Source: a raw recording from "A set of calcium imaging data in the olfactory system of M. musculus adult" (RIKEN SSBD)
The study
Two-photon GCaMP imaging of olfactory sensory neurons and of mitral/tufted cell dendrites in olfactory bulb glomeruli of living adult mice, with controlled nasal airflow and odors. Series vary airflow rate, odor, dilution, and periodic versus continuous airflow.

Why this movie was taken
It is one trial of many, not chosen for what it shows, so it may be uneventful. Tracheotomized mouse, olfactory bulb, GCaMP3 in mitral/tufted cells (dendrites in glomeruli, inferred), cinnamaldehyde 1:1000 (dilution inferred), artificial sniffing about every 0.6 s (inferred). Both panels show the same 509 x 509 µm field, 1.99 µm per pixel. Left: gray fluorescence, fixed contrast. Right: dF/F against the mean of 48-53 s; black no change, red +30%, yellow +80%, white +150% or more, blue -25%, cyan -50%. 88 frames, 0.429 s apart, 39.9 to 77.3 s of an 81 s recording. Stimulus times are not recorded; odor onset at about 55 s is inferred from other trials. Three-frame running mean, blurred dF/F, no motion or bleaching correction; strong signals may clip. Sniffs are not resolved; fast flicker or banding may be aliasing.

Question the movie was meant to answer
Does fluorescence in this field change around the odor period, and if so where, when, in which direction and for how long?

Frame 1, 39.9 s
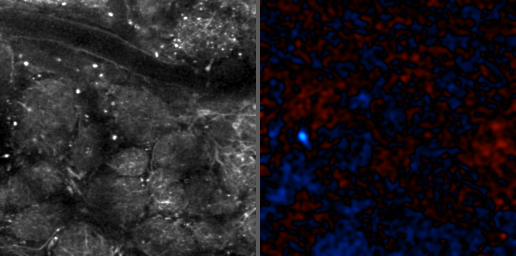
Mitral and tufted cells, the bulb's output neurons, send apical dendrites into glomeruli, the rounded, roughly 70-120 µm territories packed across this field. In the mouse, sensory axons carrying the same odorant receptor converge on each glomerulus and release glutamate onto these dendrites, while local interneurons restrain both sides. GCaMP3, presumably in the mitral/tufted cells, brightens as dendritic calcium rises with excitation. A large vessel crosses the tissue as a dark, unlabelled band. Because the trachea is opened, breathing no longer drives nasal airflow; artificial sniffs will draw cinnamaldehyde over the epithelium, testing which glomeruli its receptors recruit and whether others are suppressed.

The bulb is now in its pre-odor state, with resting fluorescence outlining the glomeruli and no strong activation in any of them. Resting activity is not perfectly even: the fibrous, dendrite-rich glomerular region at the right edge sits about 5% above its 48-53 s level, while glomeruli at the lower left and bottom sit a similar amount below theirs. These may be slow spontaneous or airflow-driven fluctuations. A far stronger deficit, about 40%, is confined to a small body with a tapering process at the lower margin of the large left glomerulus. It probably reflects one cell that is dimmer now than in the reference period, rather than inhibition of the whole unit.

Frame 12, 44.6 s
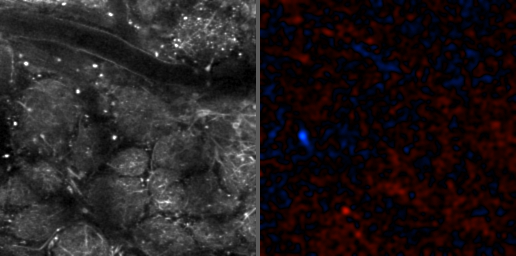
The bulb remains in its pre-odor state: glomerular activity wavers weakly, without sustained recruitment. The small oval glomerulus near the centre rises by about 10% at 40.3-40.8 s and is back near reference within about two seconds, with a smaller crest near 42.0 s. The bottom glomerulus moves from 7% below reference to slightly above, back to neutral, and up to 9% near 43.8 s. Because these fluctuations follow glomerular outlines, shared input to the dendrites of one glomerulus is a plausible cause. Their crests come about 1.5 s apart, as expected if sniffs every 0.6 s are sampled every 0.43 s, so airflow itself probably drives part of them; in other rodent work airflow evokes sensory-axon responses in about half of glomeruli [PMC13116878]. By 44.6 s a weak elevation of 2-4% spreads over the lower field.

The small body at the margin of the large left glomerulus stays about 40% below its reference until 43.8 s, then starts to brighten. Other small bright structures nearby hold constant within a few percent, so a slow calcium rise in this one cell fits better than a shift of the tissue. A strand between the left glomeruli also brightens briefly near 42.5 s.

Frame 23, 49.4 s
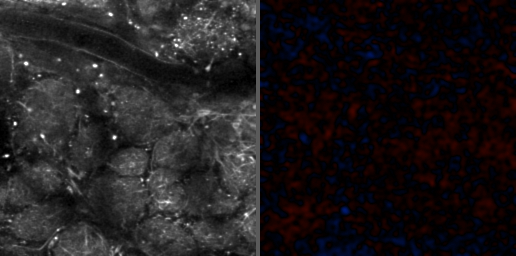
The bulb is still at pre-odor rest, but several glomeruli share a weak rhythm without sustained recruitment. The clearest crest comes at 45.1 s, when the oval glomerulus, its right-hand neighbour, the unit above that neighbour and the right-edge territory rise together by roughly 5-8% and fade within about a second; smaller crests follow near 46.3, 48.1 and 49.4 s. The punctate glomerulus beyond the vessel and the large central upper one hardly take part, which argues against a shift of the whole field. This fits airflow-driven input to some receptor types, with the 0.6 s sniffs seen through slow sampling as a rhythm of about 1.5 s.

A curved process along the top of the large central upper glomerulus brightens by about 20% at 45.1-45.5 s, and the strand between the left glomeruli brightens again near 47.6 s. Brief calcium transients in single cells could do both. The small body at the margin of the large left glomerulus climbs steadily to near its reference level, supporting slow local brightening over inhibition. The flatter map by 49.4 s is partly built in, because this moment lies inside the reference period.

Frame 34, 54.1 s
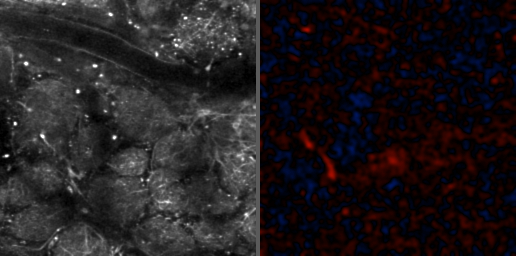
Just before the inferred odor onset, the small oval glomerulus near the centre brightens by about 8% at 54.1 s. The rise fills the unit, which fits shared excitation of its mitral/tufted dendrites. It falls on the next crest of the 1.5 s rhythm, after those near 51.1 and 52.8 s, so a stronger airflow-driven event is likelier than an early odor response, although onset is uncertain. Other glomeruli still only waver: the one below the oval unit brightens in a small part near 50.2 s, and dips of 3-4% shared by the lower-left, oval and right-hand territories at 51.9 s vanish within half a second, as a trough of the same rhythm would.

The small body at the margin of the large left glomerulus now exceeds its reference, from about 51.5 s, and by 54.1 s the process below it and an aligned strand between the left glomeruli are also brighter. The strand has brightened twice before, near 42.5 and 47.6 s, and faded each time. Neighbouring bright structures stay unchanged, so calcium rising in one or two cells fits better than movement into focus.

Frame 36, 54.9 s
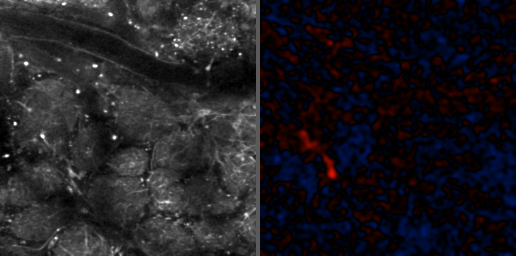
The oval glomerulus does not go on to a sustained response: its calcium rise eases by 54.5 s and is essentially gone by 54.9 s. Clearance within about a second fits one brief shared input to its dendrites, with calcium pumped out and GCaMP3 returning to rest. This makes the 54.1 s rise look like another airflow-driven crest, rather than the start of cinnamaldehyde excitation.

The dendrite-rich territory at the right edge and one of the bottom glomeruli slip about 4% under reference by 54.9 s. The dip is shallow, crosses glomerular borders and falls where the shared 1.5 s rhythm should be low, so a trough of airflow-driven input is more likely than early inhibition.

The strand between the left glomeruli strengthens further, and with the process above it nearly forms a continuous line, while the glomeruli around them do not brighten. This marks activity in individual cells rather than in a whole glomerulus; slight movement of those processes cannot be excluded.

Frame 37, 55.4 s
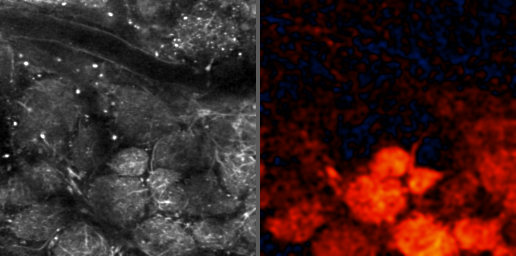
Cinnamaldehyde has probably now reached the epithelium: several glomeruli are recruited together, within about one frame, by roughly 35-40%. Sensory axons are presumably releasing glutamate, depolarizing mitral/tufted dendrites and opening calcium channels, with dendritic spikes and external tufted cells perhaps spreading excitation through each unit. The oval glomerulus, the larger one below it, its small right-hand neighbour and the two at the bottom right rise most; the lower-left, bottom and right-edge territories reach about 20% or less. A thin process leaving the small neighbour also brightens, probably a dendrite of its cells.

The unit just above that neighbour stays flat or slightly below reference, as do the large central upper glomerulus and the punctate one. Such sharp borders fit receptor-specific input and argue against a focus shift, but the faint dip of 1-2% does not yet establish inhibition. The running mean blurs exact onset. The right-edge dip at 54.9 s has reversed, so it was not developing suppression.

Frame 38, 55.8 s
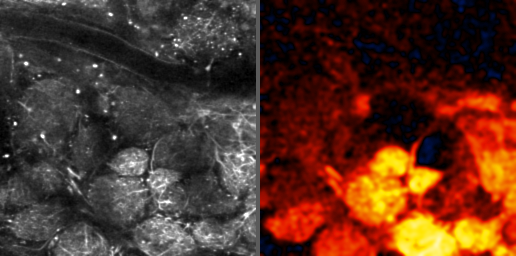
Excitation is deepening in the glomeruli already recruited and reaching new territory, as expected if receptor axons keep releasing glutamate and calcium enters mitral/tufted dendrites faster than it is cleared. The oval glomerulus, its small neighbour, the larger unit below and the two along the bottom right climb to roughly 65-90% above reference. The right-edge territory gains a similar amount from a lower start, reaching about 55%, and the fibrous strip above it, nearly flat before, now joins at about 40%. The lower-left units reach only about 30% and 10%, so drive or sensitivity differs between glomeruli. The running mean spreads the rise over neighbouring frames, so a true recruitment order is not established.

The unit above the small neighbour still does not respond: its left part stays slightly below reference beside a brightening dendrite-like process, while its right part is slightly above. Suppression is possible, but a dip of a few percent over two overlapping averages is thin evidence. The large central upper glomerulus remains almost flat, and weak haze around it and over the large left one may be scattered light or neuropil.

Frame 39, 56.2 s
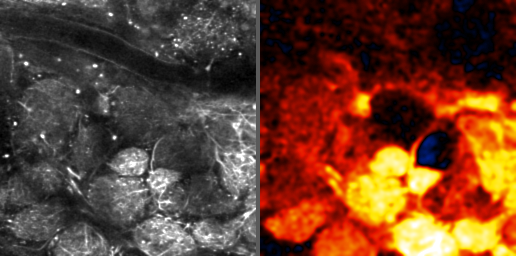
Excitation keeps building across the recruited glomeruli, so calcium entry into mitral/tufted dendrites still outpaces clearance. The oval glomerulus and the bottom pair now average about 110-120%, with small spots near the +150% ceiling of the map, and the right-edge territory and fibrous strip reach about 80%.

A compact structure beside the large central upper glomerulus more than doubles its rise, to about 80%, and fine processes leaving it brighten too. It could be an external tufted cell with its dendrites or a small dendritic tuft. The glomerulus next to it remains flat, so the two probably receive different input. The large left glomerulus now rises weakly, by perhaps 20%, through low-affinity receptor input or surrounding neuropil.

The unit above the small neighbour falls further, to roughly 7-9% below reference, over a larger, sharply bounded area. With its neighbours rising, this strengthens the case for real suppression, perhaps through interneurons or reduced tonic receptor input. Scattered light would hide such a dip, not create it.

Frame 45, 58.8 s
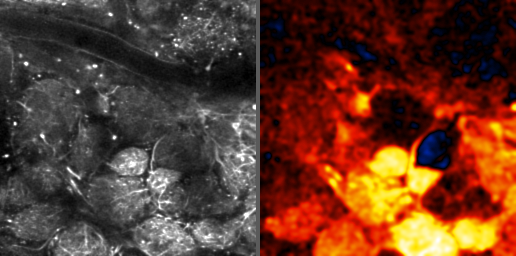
The odor response has passed its common peak, near 56.7-57.1 s, and glomeruli now follow different time courses. The fibrous strip at the upper right and the compact structure, which had risen a fraction of a second after the oval unit, peak above 100% by 56.7 s. The strip then falls fastest, most of it to about 15% by 58.8 s, while the compact structure drops to about 65% and the right-edge territory from 85% to 50%. The oval glomerulus, its small neighbour and the bottom pair decline only by about a sixth or less from peaks of 105-125%, so cinnamaldehyde is probably still arriving. Adapting receptor neurons or growing interneuron inhibition could curtail drive in the faster units; bleaching would not be this selective, though a local focus shift could add to the strip's loss.

The weakly excited area right of the small neighbour falls by half, to about 13%, perhaps because inhibition builds there or scattered light and neuropil signal decline.

The unit above the small neighbour stays 5-9% below reference throughout. It lessens slightly near 57.1 s, then deepens again by 58.8 s. More than two seconds of dimming, confined by a sharp border beside active dendrites, makes odor-evoked suppression the best reading, though its source remains unresolved.

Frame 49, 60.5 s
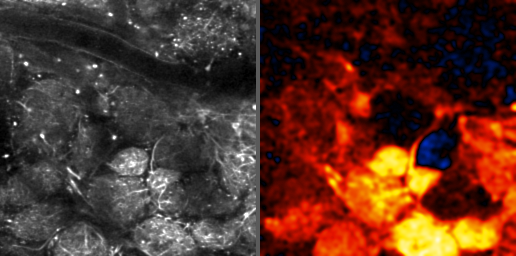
Mitral/tufted excitation is now declining slowly and unevenly while cinnamaldehyde is probably still being delivered. The oval glomerulus, its small neighbour and the two brightest bottom units lose only about 15% of their signal and still stand about 75-95% above reference, so continuing receptor input must largely offset calcium clearance there. The larger unit below the oval one fades a little more, the right-edge territory slips to about 40%, and the compact structure beside the large central upper glomerulus falls from about 65% to 40%. Receptor adaptation or interneuron inhibition could set these different rates; the movie cannot separate them. On top of the decline the recruited glomeruli pulse together, with a crest near 60.1 s, probably the sniffs seen through slow sampling.

The suppressed unit deepens slightly to about 10% below reference and fills in, now more than four seconds after it first clearly dipped. Its lasting deficit beside still-active dendrites fits maintained inhibition or reduced tonic input, not a brief fluctuation.

The large central upper glomerulus and the punctate one beyond the vessel stay within about 1% of reference on average, so neither is detectably excited or suppressed.

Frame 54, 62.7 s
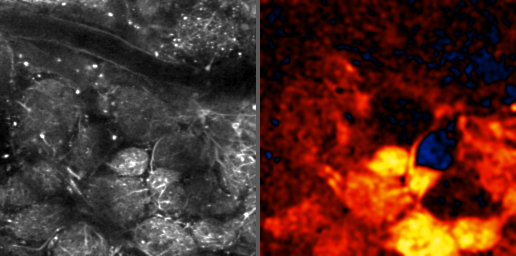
Glomeruli with strong and weaker responses are separating further, as excitation persists in some mitral/tufted dendrites while fading in others. The larger unit below the oval one loses about a third, from about 60% to 42% above reference, while the adjoining oval glomerulus and small neighbour lose only about a tenth, to roughly 80% and 66%. Such different decay in touching units points to glomerulus-specific drive, adaptation or inhibition rather than odor ending everywhere or a shared focus shift. The compact structure beside the large central upper glomerulus continues down to about 30%.

The recruited glomeruli dip together at 61.0 s and recover by 61.8 s, the lower-left ones included, a wobble that fits aliased sniffing. The suppressed unit stays about 10% below reference, now for over six seconds, which supports sustained suppression. In other imaging, dimming of mitral/tufted calcium was nearly always matched by reduced glutamate input [PMC8059884], so loss of tonic receptor drive deserves as much weight here as lateral inhibition. The large central upper glomerulus stays flat, so inhibition there is unsupported.

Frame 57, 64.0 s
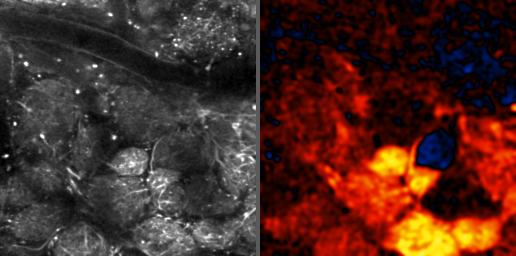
Strongly driven mitral/tufted dendrites hold much of their calcium while weakly driven territories slip. The oval glomerulus, its small neighbour and the two brightest bottom units crest at 63.1 s and ease to about 60-75% above reference by 64.0 s, so receptor input probably continues. The lower-left units fade to about 15% and 6%, and the larger unit below the oval one drops slightly to 37%. Waning weak drive could explain this, but the lower-left units dipped and recovered once before, so another wobble is possible.

The suppressed unit remains about 7-10% below reference, now for nearly eight seconds, with its border unchanged. Such stability fits a maintained balance of inhibition or reduced tonic input.

Beyond the vessel, a shallow dip of about 3% becomes more continuous, but it covers the punctate glomerulus's lower margin and extends over the dark vessel rather than filling the unit. Reduced scattered or out-of-focus signal, or perhaps a change in vessel diameter or blood absorption, fits better than glomerular inhibition.

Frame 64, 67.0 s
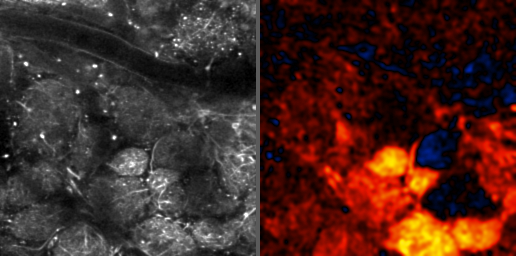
Excitation is easing further, though the recruited glomeruli still pulse. The lower-left units sit at roughly 15% and 5% above reference from 65.7 s, so waning drive now fits better than another wobble. The compact structure beside the large central upper glomerulus sinks to about 10%, nearly into its surroundings. The oval glomerulus and the bottom pair dip, then crest at 66.1 s, the oval near 80%, before slipping to about 55-65% by 67.0 s. That could be early odor offset or the falling phase of the aliased sniff rhythm.

The area right of the small neighbour, once weakly excited, is back at reference with patchy shallow dips, clearest at 65.3 and 67.0 s. Delayed inhibition is possible, but fading scattered light or neuropil signal would also expose a shallow deficit. The suppressed unit eases to about 5% below reference at 66.1 s and returns to about 8% below, so its suppression outlasts ten seconds. Its 1.5 s pulsing is also only about half as large as before odor, which would fit lost airflow-driven input.

Thin dips now trace the vessel's edge, favouring vessel movement or diameter change over inhibition there.

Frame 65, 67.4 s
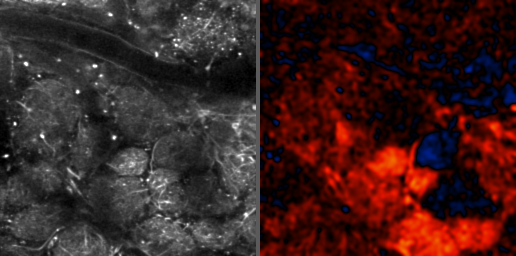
Excitation collapses together in the strongest glomeruli, which suggests that cinnamaldehyde input has just ended, about 12 s after the response began. In one frame the oval glomerulus falls from about 64% above reference to 38%, the bottom pair from about 60% to 30%, and the small neighbour from 50% to 31%, after declining only slowly for many seconds. With glutamate release from receptor axons stopping, calcium entry would cease while pumps clear the dendrites and GCaMP3 unbinds. Adaptation or inhibition would hardly switch so abruptly in separate units, and a focus shift should alter the unchanged dendrite pattern. The slight drop at 67.0 s was therefore probably the start of offset, blurred by the running mean. The weaker right-edge territory and larger unit below the oval one lose a similar fraction, about 40%, from lower starting levels, so the drive ends across recruited glomeruli.

The suppressed unit does not recover with them and stays about 8% below reference, so its inhibition or lost tonic drive has not yet relaxed. The area right of the small neighbour dips more continuously, but only by about 2%, perhaps because scattered light from its neighbours falls.

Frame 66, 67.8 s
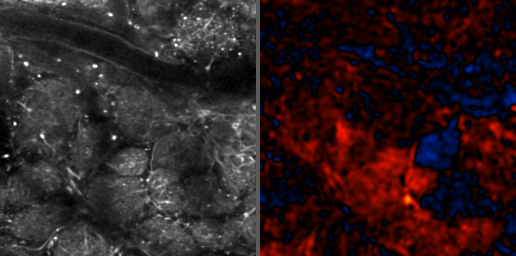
Calcium keeps clearing from the recruited mitral/tufted dendrites, confirming a real odor offset. The oval glomerulus falls from about 38% to 20% above reference, the small neighbour to about 17% and the bottom pair to 10-12%. The right-edge territory and the larger unit below the oval one fall to about 7% and 13%, from lower starting levels. Most of the excess signal is lost within about a second, as expected when receptor input stops and pumps outpace calcium entry, with GCaMP3 unbinding and the running mean slowing the apparent fall.

One compact spot at the small neighbour's lower margin rises instead, from about 45% to 57%, with a short process attached. It may be a single cell or dendrite excited at offset or released from inhibition.

The suppressed unit does not rebound; it stays about 10% below reference, and its dip becomes more continuous on the right and extends up a narrow strip. Lingering inhibition or slow return of tonic input fits, while loss of scattered light from its neighbours could uncover the extra area. The lower-left units are back at or just above reference.

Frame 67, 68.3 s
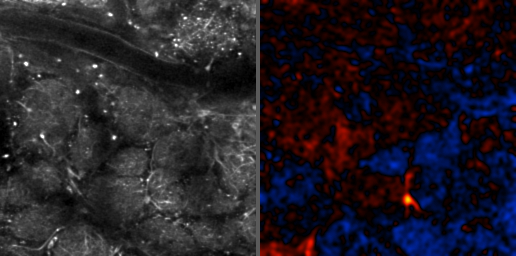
Mitral/tufted dendrites that cinnamaldehyde drove hard now swing below their pre-odor calcium level instead of settling at it. The oval glomerulus drops from about 20% above reference to 9% below, the bottom right pair fall to about 7-11% below, and most of the small neighbour also crosses slightly under. Interneuron inhibition outlasting receptor input, after-hyperpolarization or reduced tonic input could produce this undershoot. Bleaching is too slow for such a step. A focus shift is less likely, because the oval unit's undershoot stops sharply at the larger unit below it, which stays slightly above reference.

The compact spot at the small neighbour's margin climbs further, to about 70%, with processes now clear above and below it. This shape suggests one juxtaglomerular neuron, perhaps an external tufted cell, active around offset. Other imaging has found juxtaglomerular neurons whose calcium rises specifically at odor offset [PMC3578271]. Sideways movement is unlikely, because the tissue has drifted by well under 1 µm.

The suppressed unit stays about 10% low without rebound, but no longer stands apart from its dimmed neighbours.

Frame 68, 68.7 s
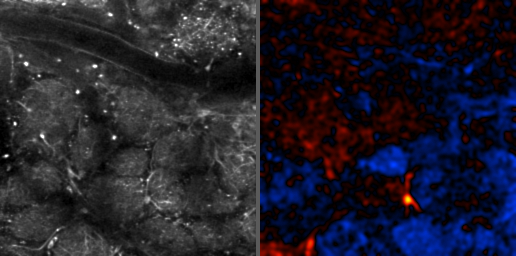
The post-odor undershoot deepens in recently excited glomeruli, while the unit suppressed during odor shows at most a first hint of recovery. The oval glomerulus reaches about 16% below reference across its whole outline, the bottom right pair about 12-15% below, and the right-edge territory and small neighbour join at roughly 8-9% below. The suppressed unit moves only from about 10% to 8% below reference and becomes patchy, no more than its usual wavering, so opposite movement is not yet established. Uniform bleaching or defocus would not spare the larger unit below the oval one, which stays slightly above reference. Probably, inhibition, after-hyperpolarization or loss of tonic input holds down the recently excited mitral/tufted dendrites about a second after offset.

The compact spot and its processes climb slightly to about 75% as the surrounding small neighbour falls. This suggests sustained calcium in one cell rather than reactivation of its glomerulus.

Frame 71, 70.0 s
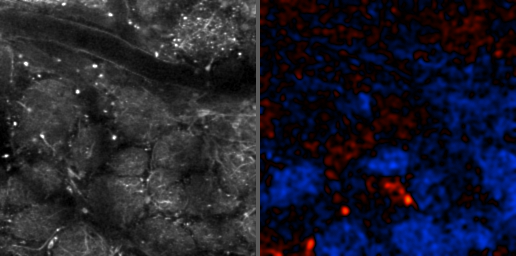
The post-odor undershoot persists while the odor-suppressed unit recovers. The oval glomerulus and bottom right pair stay about 14% below reference and the right-edge territory about 11%, so whatever lowers dendritic calcium outlasts offset by more than two seconds. The suppressed unit meanwhile rises from 8% to 3% below reference by 69.1 s. The upper of the lower-left units, driven only weakly by odor, sinks to about 12% below, whereas its lower companion and the larger unit below the oval one stay near reference. The undershoot therefore does not simply scale with prior excitation. The oval, bottom, right-edge and dipping lower-left units all pulsed with the sniff rhythm before odor, while the two spared ones hardly did, so reduced airflow-driven input is a good candidate, though lateral inhibition remains possible. The steady large central and punctate glomeruli argue against bleaching.

The compact spot peaks near 77% at 69.1 s, then falls to about 50% and its upper process fades, as expected if calcium clears from one juxtaglomerular cell. A new spot beyond the larger unit's lower margin appears by 69.1 s, at a place that had brightened near 45 s, and a patch of branched processes inside that unit strengthens to about 30%. The tissue has drifted by less than 1 µm, so calcium in single cells or dendrites is likelier than displacement.

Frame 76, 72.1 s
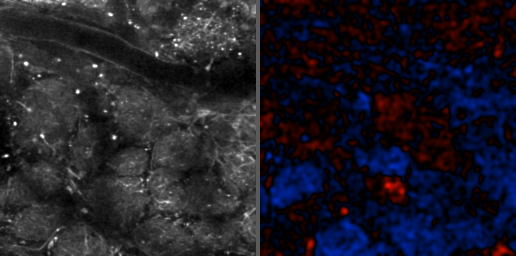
The odor-suppressed unit has climbed back to its pre-odor calcium level, first reaching it at 70.4 s, about three seconds after offset. It then wavers between reference and about 4% above, with crests near 70.9 and 72.1 s in keeping with the sniff rhythm. Lifted inhibition or returning tonic input would fit the recovery, but so small an excess does not establish a rebound. The large central upper glomerulus beside it, barely touched by odor, stays about 3-5% above reference; bleaching would have dimmed both.

The oval glomerulus, the bottom units, the upper of the lower-left units and the right-edge territory remain about 6-10% below reference, easing from 10-14%. Their after-response thus lasts at least four seconds.

The compact spot at the small neighbour's margin fades into its surroundings by 71.7 s, favouring calcium clearance over lasting displacement. The patch of branched processes inside the larger unit persists near 30%, perhaps local dendritic calcium.

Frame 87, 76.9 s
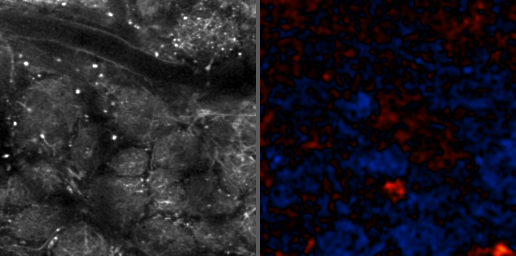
The recruited mitral/tufted dendrites are creeping back toward rest but have not fully reached it, more than eight seconds after the undershoot began. The upper of the lower-left units recovers most, from about 13% below reference at 73.0 s to about 4%. The bottom units ease to about 4-7% below, the oval glomerulus to about 8% and the right-edge territory to about 6%. Prolonged interneuron inhibition, hyperpolarization or reduced tonic input could last this long. In the oval unit the sniff rhythm is also less than half its pre-odor size, which favours weaker airflow-driven input. The punctate and large central glomeruli sit slightly above reference, so general bleaching does not explain the deficit.

The odor-suppressed unit wavers within about 3% of reference with the 1.5 s rhythm, now as large as before odor, so it has recovered in level and in responsiveness.

The spot beyond the larger unit's lower margin is gone by 73.4 s, favouring a brief calcium event. The patch inside that unit stays near 25-30%, and a patch at the bottom right corner strengthens steadily to above 40%. Sustained local calcium or movement in depth could explain both; sideways drift is too small.

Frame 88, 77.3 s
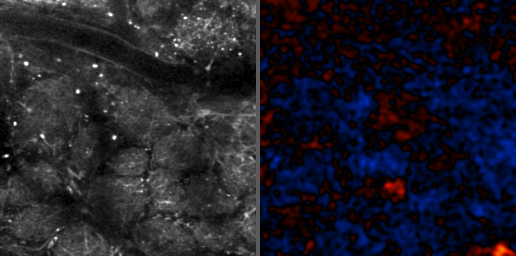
The bulb ends this record without fully returning to its pre-odor state: about nine seconds after their undershoot began, the mitral/tufted dendrites of the oval glomerulus are still roughly 9% below reference, and the right-edge territory about 7% below. Lingering interneuron inhibition or reduced tonic input could hold calcium down this long. Steady signal in the unresponsive upper glomeruli argues against general bleaching, but without a longer record slow local drift cannot be excluded.

Little else changes beyond ordinary flicker. The odor-suppressed unit slips about 3% to just under reference, as expected for a recovered unit that wavers with the sniff rhythm. The large central upper glomerulus keeps its weak excess, while shallow dimming of about 3% spreads over the large left glomerulus without following its border, so aliased sniffing or slight defocus explains it better than new inhibition. The patch inside the larger unit holds near 25%, and that at the bottom right corner still grows slightly, so the latter has not settled as a fixed displacement would.

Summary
Sensory axons sharing an odorant receptor converge on one glomerulus and excite mitral/tufted dendrites, while interneurons restrain both; GCaMP3, presumably in these dendrites, reports their calcium. Before odor, several glomeruli wavered together by a few percent with a period near 1.5 s, as expected if the inferred 0.6 s sniffs are sampled slowly, so airflow probably drives them; the oval unit's 8% rise at 54.1 s was one such crest. At 55.4 s several lower and right-hand glomeruli rose together, probably as cinnamaldehyde arrived. Their common peak came near 56.7-57.1 s, with the strongest 105-125% above reference. The fibrous strip and right-edge territory then faded quickly, whereas the oval unit, its small neighbour and the bottom pair declined slowly to about 60-75% by 66.6 s. One unit touching these active glomeruli instead fell to about 10% below reference, and the large central upper and punctate glomeruli stayed nearly flat. Excitation collapsed from 67.0 to 68.3 s, suggesting odor offset. The strongly driven oval and bottom pair then undershot by up to 12-16%; the oval unit and right edge were still 7-9% low at 77.3 s. The suppressed unit was back at reference by 70.4 s.

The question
Yes, fluorescence changes around the inferred odor period. Increases occupy the lower and right-hand glomeruli from 55.4 s to about 67.8 s, roughly 12 s (frames 55.4 and 62.7 s). A decrease occupies the unit above the small neighbour, uncertain at 55.4 s, clear by 56.2 s, near 10% at most, and lasting until about 70 s. After offset, many excited units dip below reference (68.3 s) and remain partly low at 77.3 s. The movie clearly answers where and in which direction, but only partly when and for how long: stimulus times are unrecorded, the running mean blurs onsets, and the record ends before full recovery. Stable unresponsive glomeruli argue against general bleaching. One trial cannot prove odor specificity.

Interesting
1. One glomerulus is suppressed beside excited ones, with a sharp border (62.7 s). Its sniff rhythm, among the strongest before odor, halves during odor and returns afterward, which favours lost airflow-driven input; in other work suppressed mitral/tufted calcium nearly always came with reduced glutamate [PMC8059884]. Lateral inhibition remains possible. I am fairly confident of the suppression, not of its source. Repeat trials with clean air, image receptor axons in the same glomerulus, and block GABA receptors locally.

2. Dendrites undershoot within about a second of offset (68.3 s), and a weakly driven lower-left unit also dips. The undershoot is mostly in glomeruli with a sniff rhythm before odor, and spares the larger unit below the oval one, which was strongly excited but hardly rhythmic. Reduced airflow-driven input, perhaps from adapted receptor neurons, would fit; but the strip dips with little rhythm, so inhibition or after-hyperpolarization may contribute. Confidence in the undershoot is high, in its cause low. Sniff-resolved imaging with airflow stopped and restarted, plus GABA block, would test this.

3. A compact spot with processes, at the small neighbour's margin, brightens from 67.8 s as its glomerulus falls, and fades by 71.7 s. It may be one juxtaglomerular neuron, perhaps an external tufted cell; such neurons can respond to offset [PMC3578271]. Confidence is moderate: sideways drift stayed below 1 µm, too little to explain it, but movement in depth was not measured. Fast volumetric imaging with a calcium-insensitive marker, then targeted recording, could decide.

